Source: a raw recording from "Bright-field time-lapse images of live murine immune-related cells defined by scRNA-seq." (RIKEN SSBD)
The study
The depositors filmed single live mouse cells in bright field, then isolated each with an automated cell picker and profiled it by single-cell RNA sequencing, which gave its type. One set covers three cell lines (T cell, leukemia, hematopoietic progenitor); the other covers primary blood CD4+ T, CD8+ T and B cells.

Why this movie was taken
It is one of many recordings in a collection pairing label-free images with sequencing-defined cell types; it was not chosen for a particular event and may be uneventful. This cell was assigned to the leukemia line; the three lines were imaged as a mixture (inferred from the file name). Single panel, greyscale transmitted light, one focal plane, Nikon Ti2-E inverted microscope, 20x objective. There is no reporter: brightness is optical contrast and depends on focus. 30 frames, 1 min apart, 0 to 29 min. The field is 32 x 32 µm, enlarged 4x (bicubic) to 0.08 µm per pixel, with fixed contrast and no frames dropped or averaged. The crop appears re-centred on the cell in each frame (inferred), so travel across the dish cannot be read. No treatment or stimulus is recorded; medium, temperature and substrate are unknown.

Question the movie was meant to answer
No specific question is stated for this movie. What can be seen of this cell's outline, size and internal texture over 29 min, and does any of it change?

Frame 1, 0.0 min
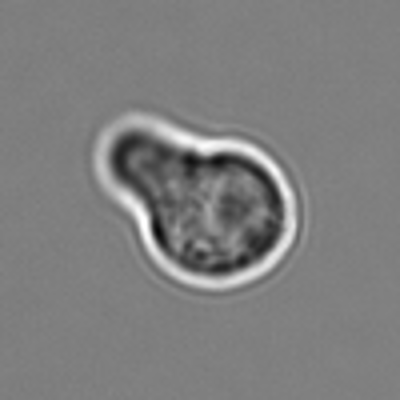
This murine leukemia-line cell has already broken symmetry: a rounded body about 11-12 µm across extends one blunt, finger-like protrusion, roughly 5-6 µm wide, giving a total length near 17 µm. Blood-lineage cells like this carry a large nucleus in a modest rim of cytoplasm, wrapped by a membrane on a thin actomyosin cortex. In other leukocytes, cortical tension keeps the cell round; where the cortex weakens or detaches, internal pressure pushes out a bleb, while local actin polymerisation drives pseudopods, and myosin contraction can pull a tail, or uropod, behind a moving cell.

The smooth, broad lobe could be any of these, and one frame cannot give its direction of growth. Its base is drawn in on both flanks to a similar depth, a little under 1 µm, as a sharp cleft on one side and a gentler curve on the other, so it may be a contracted cortical neck. The lobe looks smoother than the body, which holds mottled texture and small dense granules or vesicles near the margin opposite the sharp cleft; the nucleus has no certain boundary. The continuous, sharp edge suggests an intact membrane, so the cell is probably alive. A late division stage is less likely, given the very unequal lobes.

With no stimulus recorded, the movie tests whether this shape is stable or is being actively remodelled over 29 min, before the cell is picked for sequencing.

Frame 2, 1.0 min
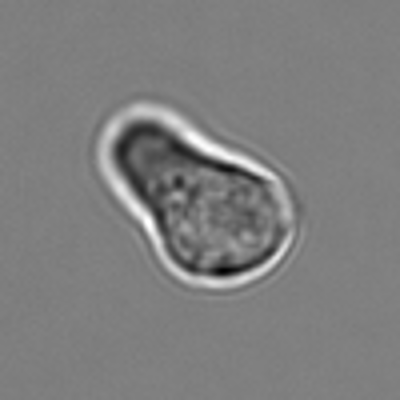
The cell is actively remodelling its cortex: within one minute the cleft at the lobe's base has opened out, and the adjoining shoulder of the body has flattened, turning a body-plus-finger into a pear shape. The lobe persists at roughly the same overall cell length, so it is neither clearly extending nor being withdrawn. Its broader base suggests that local constriction relaxed, or that cytoplasm was redistributed into the neck. The cleft is therefore better read as a transient fold or contraction than as a fixed neck, which further weakens the division reading.

At the body's far end, the cell now has a short, low-contrast stretch of margin beginning at an angular corner. This may be a thin protrusion or a shallow new bleb, though a tilt out of focus could look similar. Dense granules now sit near the lobe's base rather than mainly along the body margin, consistent with internal flow or cell rotation; at one-minute spacing, individual granules cannot be matched. The lobe tip remains comparatively smooth.

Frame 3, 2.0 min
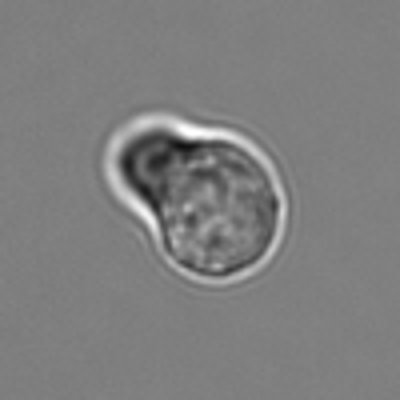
The cell is rounding up: its lobe shortens into a blunt knob while the body swells back toward a near circle about 10-11 µm across. The flattened shoulder now bulges outward and a shallow indentation returns at the lobe's base, so cytoplasm probably flowed from the lobe and neck into the body. A more uniformly tensed actomyosin cortex could drive this, with partial retraction of the lobe. The loss of roughly 1-2 µm in overall length fits, but the lobe's thicker, blurred edge means it may also have tilted out of focus, which would shorten it in projection.

At the far end, the angular corner and faint margin have given way to a smooth, continuous edge, so that feature was transient, whether a small protrusion or a tilt. The granule cluster near the lobe's base has dispersed or left focus, and the lobe now holds a dark central spot, either an organelle or an optical effect of its curved surface.

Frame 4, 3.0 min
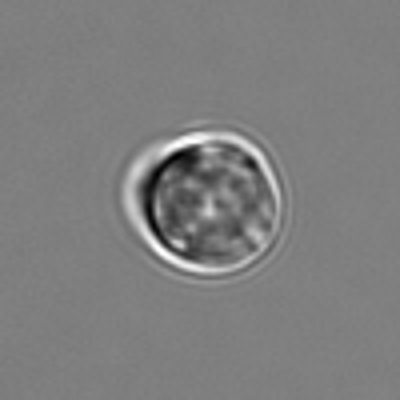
The cell has lost its lobe in projection and is now nearly round, about 12 by 11 µm, after measuring roughly 15 µm along its long axis a minute ago. Retraction would continue the rounding already under way: cortical tension pulls the lobe in and pushes its cytoplasm back into the body. The alternative is that the cell rolled, leaving the lobe above or below the focal plane. A broad, blurred edge with a dark crescent remains on the lobe's former side, so a residual bulge or an out-of-focus lobe is possible. Body size cannot decide between these, because absorbing so small a lobe would widen the body by only about half a micrometre.

The opposite shoulder has flattened beside a new dark spot, and its adjoining margin is fainter. The interior looks coarser, with different granules in view, which fits rotation or a focus change as well as internal mixing. If the lobe soon reappears at full length, tilting becomes more likely.

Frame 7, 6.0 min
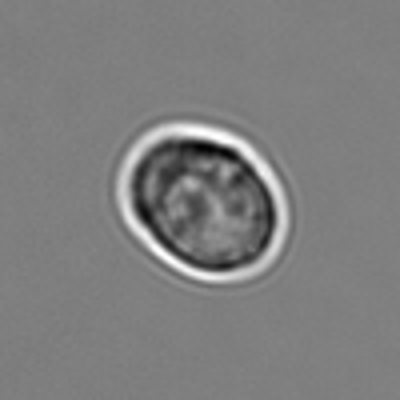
The cell keeps remodelling its cortex, passing from near-round to a broad oval about 14 by 11 µm. At 4 min, the margin opposite the former lobe carries a thin, pale crescent, with the granular cytoplasm set back behind it. By 5 min that margin is a single sharp edge again. In other cells, blebs swell within tens of seconds, then a new actomyosin cortex forms inside and retracts them over a minute or two (PMC4632591), so a shallow bleb is plausible, though a thin actin-driven sheet or brief tilt would look similar.

By 6 min the lobe side has become a broad, blunt end. One flank is nearly straight there, at most barely dented, and the opposite flank stays convex, so no real neck separates this end from the body. The narrow finger has not returned at full length, so tilting alone explains little; cytoplasm may simply have shifted toward that end as the whole cell elongated. The thicker, more even halo suggests a focus shift, so some widening may be optical. A smoother central region with darker spots could be the nucleus with nucleoli, but its boundary remains uncertain.

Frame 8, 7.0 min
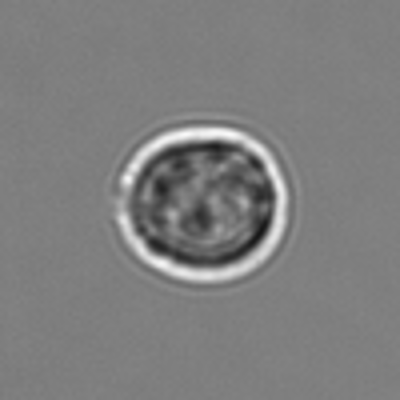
The cell is rounding up again, but only modestly: the oval has shortened by a little over half a micrometre and widened by about as much, to roughly 13 by 11-12 µm, with its projected area almost unchanged. Opposite changes in the two axes fit cytoplasm returning to the body under a more evenly tensed cortex. The long axis has also turned by roughly 45°, so part of the change may be the cell rotating or rolling.

On the former lobe side, the cell now has a short stretch of margin, about 2 µm wide, where the edge contrast nearly disappears between two brighter points. A small bleb or thin actin-based protrusion would scatter less light and could produce this gap; a local surface tilt is also possible, and nothing suggests cytoplasm leaking out.

Dark spots have rearranged and fine arcs now run inside the opposite margin. These could trace the nuclear edge, but they may be diffraction fringes, so nuclear movement cannot be claimed.

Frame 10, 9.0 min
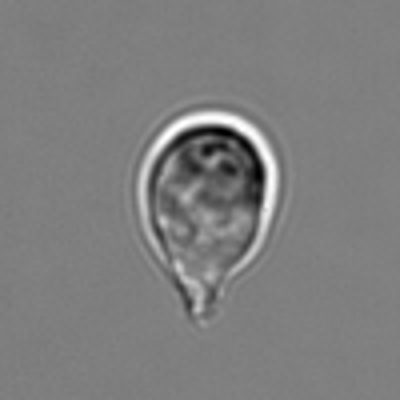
The cell has polarised into a teardrop, drawing out a tapered tail within a minute. At 8 min it was still nearly round, about 12-13 µm across, with only a narrow stub interrupting the margin. By 9 min it spans about 17 µm, with the body narrowed to roughly 11 µm, so cytoplasm has probably been redistributed along the new axis.

Unlike the smooth, blunt lobe at 0 min, this tail narrows over its last 4 µm and holds streaks that could be membrane folds. That fits a uropod, or an attached point stretched as the body pulls away; in other leukocytes, myosin contraction forms such rears. A thin protrusion growing outward is also possible, and with travel hidden, the leading end cannot be assigned.

The densest dark spots lie on the far side from the stub at 8 min, but well off its axis, and by 9 min almost directly opposite the tail. The process moved only about 30° round the cell while the dark spots moved roughly twice as far, so rigid rotation alone does not explain it: organelles probably shifted, or came into view, as the tail formed. The 7 min margin gap lay a further 60° or so round the margin from the stub, so it may be unrelated.

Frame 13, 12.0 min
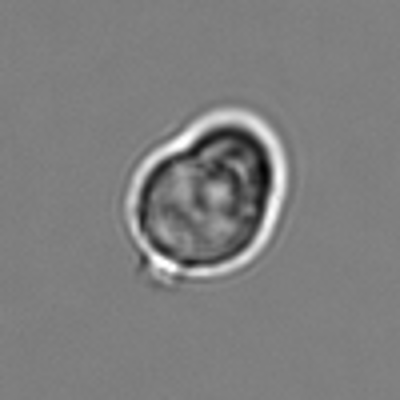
The cell keeps an axis with two unlike ends while it withdraws and remakes its thin process, and it is now constricting between those ends. By 10 min the 17 µm teardrop has become a smooth oval about 14 µm long, with the process retracted or out of focus. At 11 min a pale, granule-free wedge emerges from nearly the same end, and by 12 min only a ragged stub remains outside a smooth margin.

Dense granules stay at the opposite end throughout. The flank beside them flattens at 11 min and then folds into a cleft, setting off a lobe about 7 µm wide from the larger, paler body. Local actomyosin contraction probably makes this waist, though a bulging lobe could also create it.

The 9 min uropod reading now looks less secure: a thin, organelle-poor, rapidly renewed process also fits an actin-driven ruffle. In migrating lymphocytes, organelles gather behind the nucleus, so the granular lobe could instead be the rear; hidden travel leaves this unresolved.

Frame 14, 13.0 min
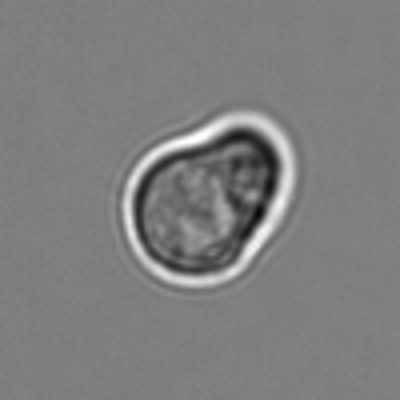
The cell now narrows on both flanks, so the one-sided cleft has become a broad waist between granular lobe and pale body. The original cleft is broader and smoother but about as deep as before, while the opposite flank, convex a minute ago, has flattened into a very slight indentation. Cortical contraction spreading around the cell could do this, as could cytoplasm being pushed into the lobe; the roughly 1 µm gain in length fits either.

The organelles are more clearly sorted: dark granules and bright vesicle-like spots crowd the lobe, separated by a curved boundary from a large, finer-textured region that is probably the nucleus. This strengthens the view of the lobe as an organelle-rich rear, though hidden travel still prevents proof.

The ragged stub at the opposite end has gone, leaving a smooth margin, so the process has probably been fully retracted, unless the slight focus change hides it. Fine arcs inside the body's margin near the new indentation could be membrane folds or diffraction fringes.

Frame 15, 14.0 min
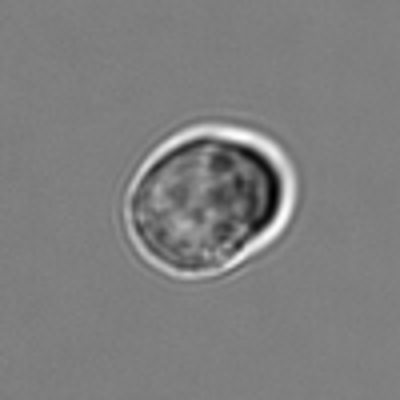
The cell has relaxed its waist and drawn the granular lobe back into the body, shortening by a little over 1 µm, from a pear 14-15 µm long to a broad oval of roughly 13 by 11 µm, within a minute. The original cleft has opened into a convex flank with a faint corner, and only the newer indentation remains, as a shallow notch. Loss of local actomyosin contraction, with cortical tension evening out, would let cytoplasm flow back, and this rapid reversal argues further against a division furrow. Rolling could also foreshorten the lobe: the rim is now thick on the lobe side and thin opposite, suggesting a tilted or unevenly thick cell.

Dark patches now spread through the body, and the curved boundary I took for the nuclear edge is lost, so the sharp sorting was either transient or dependent on viewing angle, although darker material still lies mainly toward the former lobe. Small bright spots beside the notch probably mark membrane wrinkled as the surface shortened, although vesicles would look similar.

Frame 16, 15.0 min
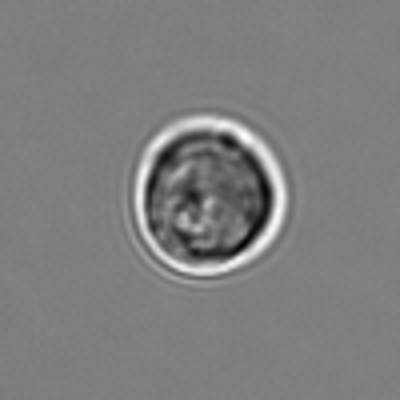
The cell completes its rounding, ending near-circular at about 12 µm across, as it did at 3 min. Its long axis lost 1-1.5 µm while the short axis gained about half a micrometre; the projected area fell by a few per cent at most. That fits an evenly tensed cortex returning cytoplasm from the long axis to the flanks, with no clear sign that the cell became taller; the changed rim also indicates a focus change.

The last indentation has smoothed into a nearly straight flank, and the bright spots beside it are gone. Membrane wrinkles pulled flat would explain this, as would vesicles leaving focus.

Next to that flank, the dark inner edge sits about 1 µm behind the outer margin, leaving a pale, granule-poor crescent like the one at 4 min. This may be a shallow bleb that the cytoplasm has not yet filled, or an overlapping fold. A dark spot at a slight kink across the cell could be another small fold. Coarse texture now gathers off-centre beside a finer-grained region, possibly the nucleus, but rotation could produce the same view.

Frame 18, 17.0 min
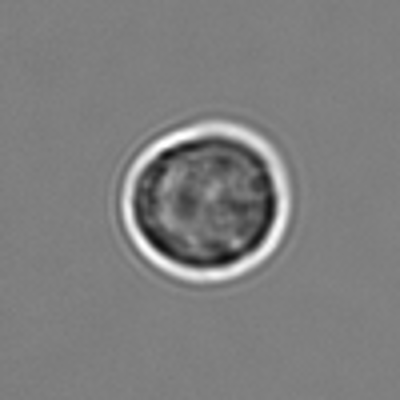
The cell stays rounded but its cortex is not at rest: it makes small, short-lived bulges and flats rather than building a long lobe. By 16 min the flank that carried the pale crescent has its dark inner edge back at the margin, so that crescent lasted under two minutes. This fits a shallow bleb filling or retracting, though a brief tilt would also work.

At 16 min the cell was also angular, with a flattened shoulder beside a low bulge that has a blurred rim and a slight notch at its base. By 17 min the notch has smoothed, the shoulder is only slightly flat, and the cell is a broad, near-round oval about 12-13 µm across. The widening of roughly half a micrometre since 15 min probably reflects spreading, rolling or focus rather than growth.

Coarse granules gathered toward the bulge at 16 min; by 17 min a thin dark granular band lies beneath that margin, outside a pale curved line. Inside it, the large, finer-textured region could be the nucleus pressing organelles into a cytoplasmic rim, but the loss of internal contrast makes this tentative.

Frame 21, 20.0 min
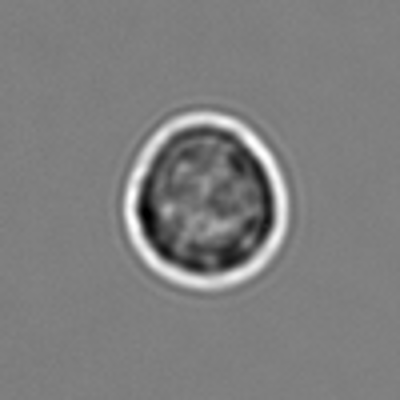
The cell is leaving its rounded state and re-forming a mild polarity, with a narrower end opposite its organelles. At 18 and 19 min it stays a slightly angular round. By 20 min it is egg-shaped, about 13 by 12 µm, with straightened flanks converging on a blunt end. The cell has not lengthened; it has only become unequal end to end, mostly in the last minute. Uneven cortical tension could press cytoplasm from one end into the other, although rolling an already asymmetric cell would look similar.

The granular band seen at 17 min remains a coherent patch and shifts along the margin through 19 min, as whole-cell rotation or organelle movement around the nucleus would produce. At 19 min it forms a crescent beside a large, finer-textured round region, which strengthens the nuclear reading; concentric fringes still make the boundary uncertain.

By 20 min coarse, dark material spreads around the broad end, with another dark spot near one flank. Granules opposite the narrower end repeat the arrangement at 9 min, but no thin process has emerged.

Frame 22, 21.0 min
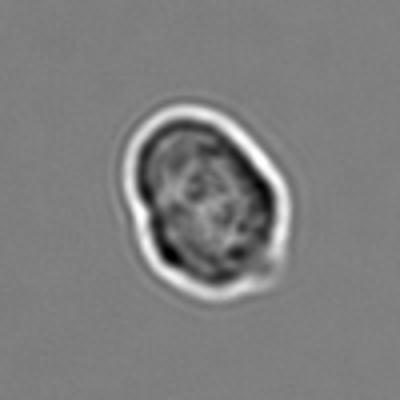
The cell has broken its rounded state within a minute, putting out a thin process while its body elongates. The egg of about 13 by 12 µm is now an oval about 15-16 µm long, or roughly 17 µm with the process, while its width stays near 12 µm. One flank has straightened and the other has a small notch, as local cortical contraction or folding would produce while cytoplasm is pushed along the new axis. Projected area rises by roughly a tenth, part of it the process itself, so the cell may also have flattened.

The process is a pale wedge 2-3 µm across whose outer edge almost disappears. Like the 11 min wedge, it lacks visible granules, so a thin actin-driven ruffle or fresh bleb fits better than a thick, organelle-filled lobe; a stretched attachment remains possible.

Dense spots now lie close to its base, and it arises beside the formerly broad, organelle-rich end. This weakens my single-axis reading, in which granules sit opposite the process: either the cell rotated, or protrusion sites are chosen independently of organelle position.

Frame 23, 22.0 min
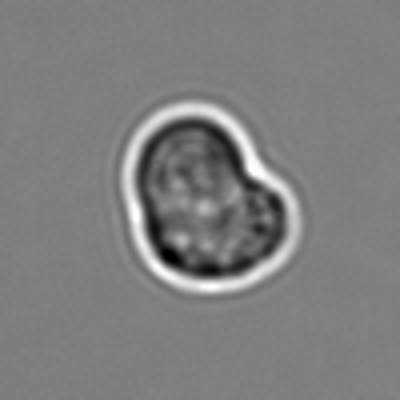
The cell is constricting its formerly straight flank into a sharp cleft, setting off a rounded, organelle-rich lobe about 6-7 µm wide. The flank moves in by a little under 1 µm while the lobe's outer edge advances by slightly more than 1 µm, so the cleft comes from inward folding and outward bulging together. Local actomyosin contraction could fold the flank and squeeze cytoplasm into the lobe, or pressure could push the lobe out through a weaker stretch of cortex beside a resisting band. The older notch on the opposite flank has become shallower, so contraction does not simply tighten all around the cell.

The pale wedge beside the lobe has gone, leaving a smooth margin with a faint dip. It was probably retracted or absorbed into the lobe's base; a bleb filling with cytoplasm would look similar.

Dark granules fill the lobe, and the larger body is finer-textured with faint arcs, much as at 12-13 min. Sorting of organelles beside a bulky nucleus therefore seems to recur. The dense marginal spot and old notch keep nearly the same positions, making large rotation unlikely this minute.

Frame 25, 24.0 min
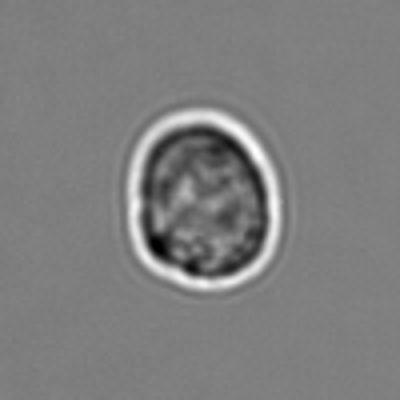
The cell reverses its constriction in two steps: the cleft opens first, then the lobe is drawn into the body. By 23 min the deep cleft is a nearly straight flank, although the lobe still projects as a blunt corner. By 24 min that flank is convex and the cell is a compact oval about 13-14 by 11 µm. Local contraction probably relaxed first, letting tension in the surrounding cortex pull the lobe in. Projected area falls by roughly a tenth, mostly in the second minute, so the cell may also have become taller or rolled.

Fine granules stay crowded in the lobe at 23 min, then spread along the same end beneath a coarser-textured body. The organelles therefore remain asymmetric without a deep cleft to confine them, consistent with a bulky nucleus displacing them. The dense marginal spot persists nearby, arguing against a large roll. Beside it, a small new dent at 24 min suggests local folding or contraction continues.

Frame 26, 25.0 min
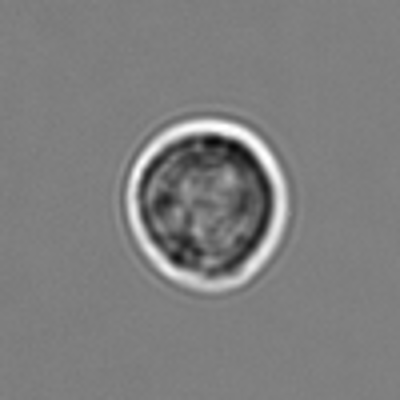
The cell continues rounding but has one weak spot in its contour: its long axis shortens by about 1 µm while its width gains roughly half a micrometre, leaving it about 12-13 by 12 µm. Cortical tension evening out after the lobe's withdrawal would do this, with cytoplasm returning to the middle; the projected area barely changes.

At the end where the granules had gathered, some 50-60° round the margin from where the lobe's tip had projected, the cell now carries a low, pale cap about 5 µm wide between two slight corners, with a dimmer edge and little dark cytoplasm beneath it. A shallow bleb or thin actin-based protrusion fits. A remnant of the lobe is less likely unless the cell turned. The 24 min dent lies at or near one corner, so it may have become the cap's boundary.

Dark granules cluster beside this cap, but the single dense marginal spot has broken into several smaller ones and new dark patches line the opposite margin. Organelle asymmetry is therefore weaker, through either mixing or modest rolling.

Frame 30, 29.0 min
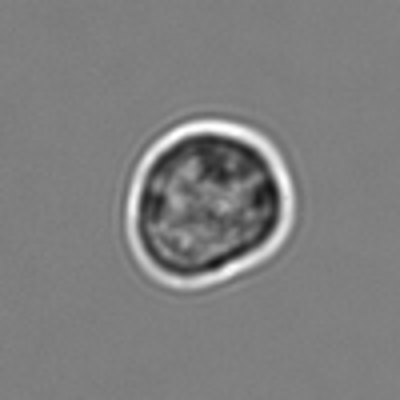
The cell finishes rounding, then breaks symmetry again, so the movie ends with its shape still being remodelled. By 26 min it is nearly circular and darker cytoplasm underlies the former pale cap, as expected if a shallow bleb filled or a thin protrusion was withdrawn. It lengthens by about 1 µm at 27 min, becomes a rounded triangle at 28 min, and by 29 min one flank is straight to slightly concave. Local cortical contraction could pull that flank inward, although the flat side may be the one from 28 min turned by modest rotation.

A ringed spot appears inside the outline at 27 and 28 min and shifts by under 1 µm. It could be a vesicle or lipid droplet, but a particle above or below the cell would look alike; its absence at 29 min, as the texture coarsens, may reflect focus.

Over 29 min the cell alternates between rounding and short-lived lobes or clefts, without clear growth, division or lysis. Whether this drives migration remains hidden.

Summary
This leukemia-line cell behaves as a pressurised body whose thin cortex repeatedly loses and regains symmetry. Probably, local actomyosin contraction folds the surface and drives cytoplasm into lobes, local actin growth or blebbing makes thin processes, and evening cortical tension restores the round form; none of these molecules was imaged. The cell began with a blunt lobe (0 min, about 17 µm long) and was nearly round by 3 min. It became oval at 6 min, drew out a tapered tail at 9 min, and put out a pale wedge at 11 min. A cleft at 12 min became a waist at 13 min, relaxed by 14 min, and the cell was round at 15 min. After several quieter minutes with small bulges, it elongated with another pale process at 21 min, then a cleft set off an organelle-rich lobe at 22 min. It reabsorbed that lobe by 24 min, was nearly circular at 26 min, and ended with one flattened flank at 29 min. Granules were often asymmetric, sometimes beside a probable nucleus. Of two other leukemia-line cells viewed from the same collection, one remodelled even more vigorously and one stayed nearly round apart from small, brief processes, so this behaviour is not unique to this cell, nor shared by all.

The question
The movie answers this partly. Outline change is clear: the cell is lobed at 0 min, oval at 6 and 14 min, elongated with a thin process at 21 min, and rounded with a flat flank at 29 min. Its rounded diameter stays near 11-13 µm and its long axis ranges from about 12 to 17 µm, with no clear growth, division or lysis. Its rounded outlines look slightly larger after 17 min than at 3 min, but the rim thickened too, so focus or flattening may explain this. Volume is unknown, because rolling, flattening and focus all alter projected size. Internal texture also changes, most convincingly when granules crowd the lobe at 13 and 22 min, but rotation and focus prevent tracking of organelles or a certain nuclear boundary. Migration cannot be judged in a re-centred crop.

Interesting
1. Clefts up to about 0.4 µm (12-14 min) and 0.9 µm (22-24 min) deep formed and opened within one or two minutes. They could reflect pulses of local myosin contraction, but at 22 min the lobe bulged outward about as far as the flank folded in, so pressure-driven bulging may contribute equally. I am confident of the reversals, but not of their cause. Myosin and F-actin reporters, with and without blebbistatin or a ROCK inhibitor, would test this.

2. Pale, apparently granule-free processes at 11 and 21 min preceded a cleft within about a minute. Protrusion and contraction might be coupled, but the 9 min tail and the pale margins at 4 and 25 min were not followed by a cleft in the next minute, so confidence is low. Faster imaging of membrane and actin would separate blebs from ruffles; Arp2/3 inhibition and many more cells would test the coupling.

3. Granules gathered in the smaller lobe beside a finer-textured region at 12-13 and 22 min, suggesting that a bulky nucleus excludes organelles from the body during constriction, or that the cell has a persistent rear. Confidence is low to moderate, given rolling. Three-dimensional imaging with nuclear, lysosomal and centrosomal markers, keeping dish coordinates, would distinguish these.

